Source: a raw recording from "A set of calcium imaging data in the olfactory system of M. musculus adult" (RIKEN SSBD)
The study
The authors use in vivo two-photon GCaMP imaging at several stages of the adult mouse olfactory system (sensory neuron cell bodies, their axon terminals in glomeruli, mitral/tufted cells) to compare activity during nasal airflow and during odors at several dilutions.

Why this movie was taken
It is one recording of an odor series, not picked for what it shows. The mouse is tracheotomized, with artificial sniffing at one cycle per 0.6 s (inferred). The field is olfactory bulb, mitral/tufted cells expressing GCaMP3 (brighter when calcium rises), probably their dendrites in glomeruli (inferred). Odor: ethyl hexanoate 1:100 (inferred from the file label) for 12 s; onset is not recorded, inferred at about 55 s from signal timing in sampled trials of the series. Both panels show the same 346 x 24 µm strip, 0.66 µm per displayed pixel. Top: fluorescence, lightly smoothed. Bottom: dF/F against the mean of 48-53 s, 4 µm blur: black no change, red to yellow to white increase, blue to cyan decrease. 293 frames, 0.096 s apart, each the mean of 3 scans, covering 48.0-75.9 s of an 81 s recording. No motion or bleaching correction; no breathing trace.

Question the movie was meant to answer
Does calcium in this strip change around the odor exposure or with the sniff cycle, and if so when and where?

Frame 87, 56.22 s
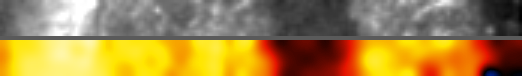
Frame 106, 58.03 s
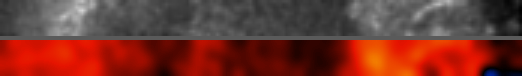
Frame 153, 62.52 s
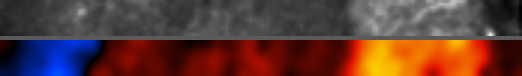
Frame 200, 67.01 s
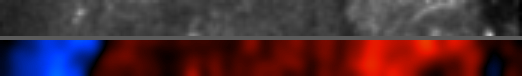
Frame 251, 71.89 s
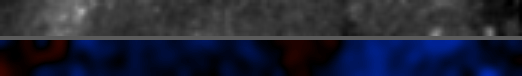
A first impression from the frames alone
Suppression of one domain and activity of a distant one begin and end together. Seen: the patch crosses below baseline near 59.6 s, when the late stretch starts climbing (about 59.5 s). At the other end, the late stretch's last clear after-pulses (about 71.1 s) coincide with the patch recovering from about 70.7 s. Between odor offset and then, the patch recovers by over half and sags again while the late stretch keeps pulsing, although the wider zone and middle are already silent. Inference: one may inhibit the other at long range, for example through short-axon cells. Alternatively both may read one slow variable such as lingering odor, which drives one set of receptors and blocks or inhibits the other. The pairing is not explained by odor on/off timing alone.

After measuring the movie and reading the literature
Two glomerular zones' paired switching fails to repeat
In one recording, one patch of a mouse's olfactory bulb fell below its resting level just as a distant stretch became active, but in the only other trial available the patch followed nearly the same course while the stretch switched on and off at quite different times, so a shared switch is not supported, although a weak influence between them cannot be ruled out.

A left-hand patch, probably a glomerulus, responds strongly to ethyl hexanoate and then sinks below its pre-odor level for about 12 s. A second stretch, beyond a middle domain, is recruited late. The first reader noticed that the patch's suppression and the stretch's activity begin and end together, and suggested long-range inhibition or a shared slow variable.

In this movie the coincidence is there, with a soft end. The patch crosses baseline at 59.66 s (59.3-60.2 s depending on ROI and baseline) and the stretch rises at 59.56 s. The patch starts its final climb at about 70.5 s and crosses up at 71.98 s, while the stretch fades gradually through 70-72 s. After odor offset the patch recovers about half-way and sags again while the stretch still pulses. Drift is below 1 µm; clipping affects only the odor peak. The starting "event", however, is where a smooth decline passes zero, with no change of slope when the stretch comes on.

The pairing appears in 1 of 2 trials. In the other trial the stretch switches on at 57.46 s, while the patch is still 73% above baseline, responds about twice as strongly, falls below baseline at 67.78 s and shows no after-pulses. The patch keeps its schedule: down 4.20 s and up 16.63 s after odor onset, against 4.40 and 16.72 s. Onset-aligned traces over 57-72 s correlate at 0.99 for the patch and 0.29 for the stretch.

Some measurements point the other way. Aligned trial differences of the two domains are weakly negative, with gain -0.06 over 57-72 s and -0.15 to -0.20 after odor offset at short lags, though near zero during 59.5-67 s. After offset the patch is about 5 percentage points deeper in the trial with an active stretch. In the second trial the stretch's sniff-locked pulses return as the patch recovers. With one trial pair, a weak coupling is possible, but it cannot account for most of the suppression.

The best-supported view is that each domain has its own odor-timed course: a stereotyped patch and a variable stretch. The patch loses and regains its sniff-locked pulses in both trials, which fits adaptation of an airflow-responsive input. That cause is inferred; receptor-level block and inhibition by steadily driven neighbours remain open. The nearest opened paper reports adapting and biphasic glomerular courses, with mitral/tufted suppression usually accompanied by reduced glutamate input (PMC8059884). Peripheral adaptation after long odors is also known (PMC4585128). The likely source paper was not readable.

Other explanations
1. The late stretch inhibits the patch, for example through short-axon cells: main cause under 5%; minor modulator about 15%. For: near-coincident start in main; the weak negative trial differences above; the unaligned difference correlation -0.59 over 58.5-67 s. Against: that is -0.29 from 59.5 s and +0.31 over 67.3-72 s unaligned, so it depends on alignment and window. Cycle residuals are inconsistent (main +0.39, other -0.19, n=13 each). Explaining the in-odor suppression in main by the stretch alone needs a gain near -0.65, far from the -0.016 to -0.20 seen. In trial 19 the stretch is below baseline through the last 4 s of suppression.
2. The patch inhibits the late stretch and its fall releases it: about 5%. Against: in trial 19 the stretch turns on with the patch at +73%, and falls silent with the patch still suppressed.
3. One slow shared variable such as lingering odor drives both: about 5%. For: in trial 19 the stretch's sniff-locked pulses, 0.03-0.05 at 68-71 s, return to 0.06-0.09 at 72-73 s as the patch recovers. Against: after-pulses vanish in trial 19 while the patch's after-suppression remains. Lingering odor could still set the patch's own recovery.
4. Inhibition from steadily driven glomeruli such as the wide zone, or odorant block at the receptor, acting on the patch: about 30% as contributor. The wide zone also repeats (aligned r 0.99 over 57-72 s), so two trials cannot exclude it. It is not the proposed pairing.
5. Movement, focus or bleaching: under 3%. Small lateral shifts, domain-specific signs, patch recovery above baseline; axial focus was not measured.

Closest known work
Nearest opened: PMC8059884 (passages read). Same: mouse mitral/tufted glomerular imaging with adapting, facilitating, suppressive and biphasic glutamate courses over repeated inhalations, varying between glomeruli for the same odor; biphasic in 26 of 748 glomerulus-odor pairs. Mitral/tufted calcium suppression nearly always came with suppressed glutamate, giving little evidence for lateral inhibition. Differs: shorter odors (2-4 s), no 12 s exposure; paired-domain timing not seen in the passages read.
PMC4585128 (passages read). Same: prolonged odor reduces glomerular-layer responses, attributed to the periphery. Differs: 30 s odor, recovery over minutes, habituation of later responses rather than an undershoot.
PMC13116878 (passages read). Same: ongoing glomerular activity is partly airflow-driven and differs between glomeruli. Differs: basal maps in awake mice.
PMC11908152 (passages read). Same: excitation and suppression in mitral/tufted glomeruli, with a model using interglomerular inhibition. Differs: concentration dependence, not paired switching.
PMC7335155 (not opened; abstract opening only): odorant antagonism at sensory neurons. Differs: mixtures, sensory inputs.
Left as new: nothing for the pairing; at most the patch's stepwise release (2 of 2 trials, one field).

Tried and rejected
Tested: ROI, baseline and smoothing choice for crossing times; estimated light spread from neighbouring domains and lateral drift with a known-shift control; within-trial correlations, trial-difference correlations and detrended cycle residuals; aligned traces and slopes; the same alignment applied to all four domains, lagged difference regression with circular-shift null and injected coupling, and clipping. Within-trial correlations were rejected as evidence because slow trends give either sign: patch versus late over 58.5-67 s is -0.49 in main and +0.84 in trial 19. The circular-shift p values are weak evidence either way: one trial pair, few independent points, many lags tried. My first draft said the earlier, stronger late response barely moved the patch; a check narrowed that. Not testable: axial focus, other dilutions, odor concentration, breathing phase, pharmacology. Ten searches used; neither the source paper nor a paired-switch report was found.

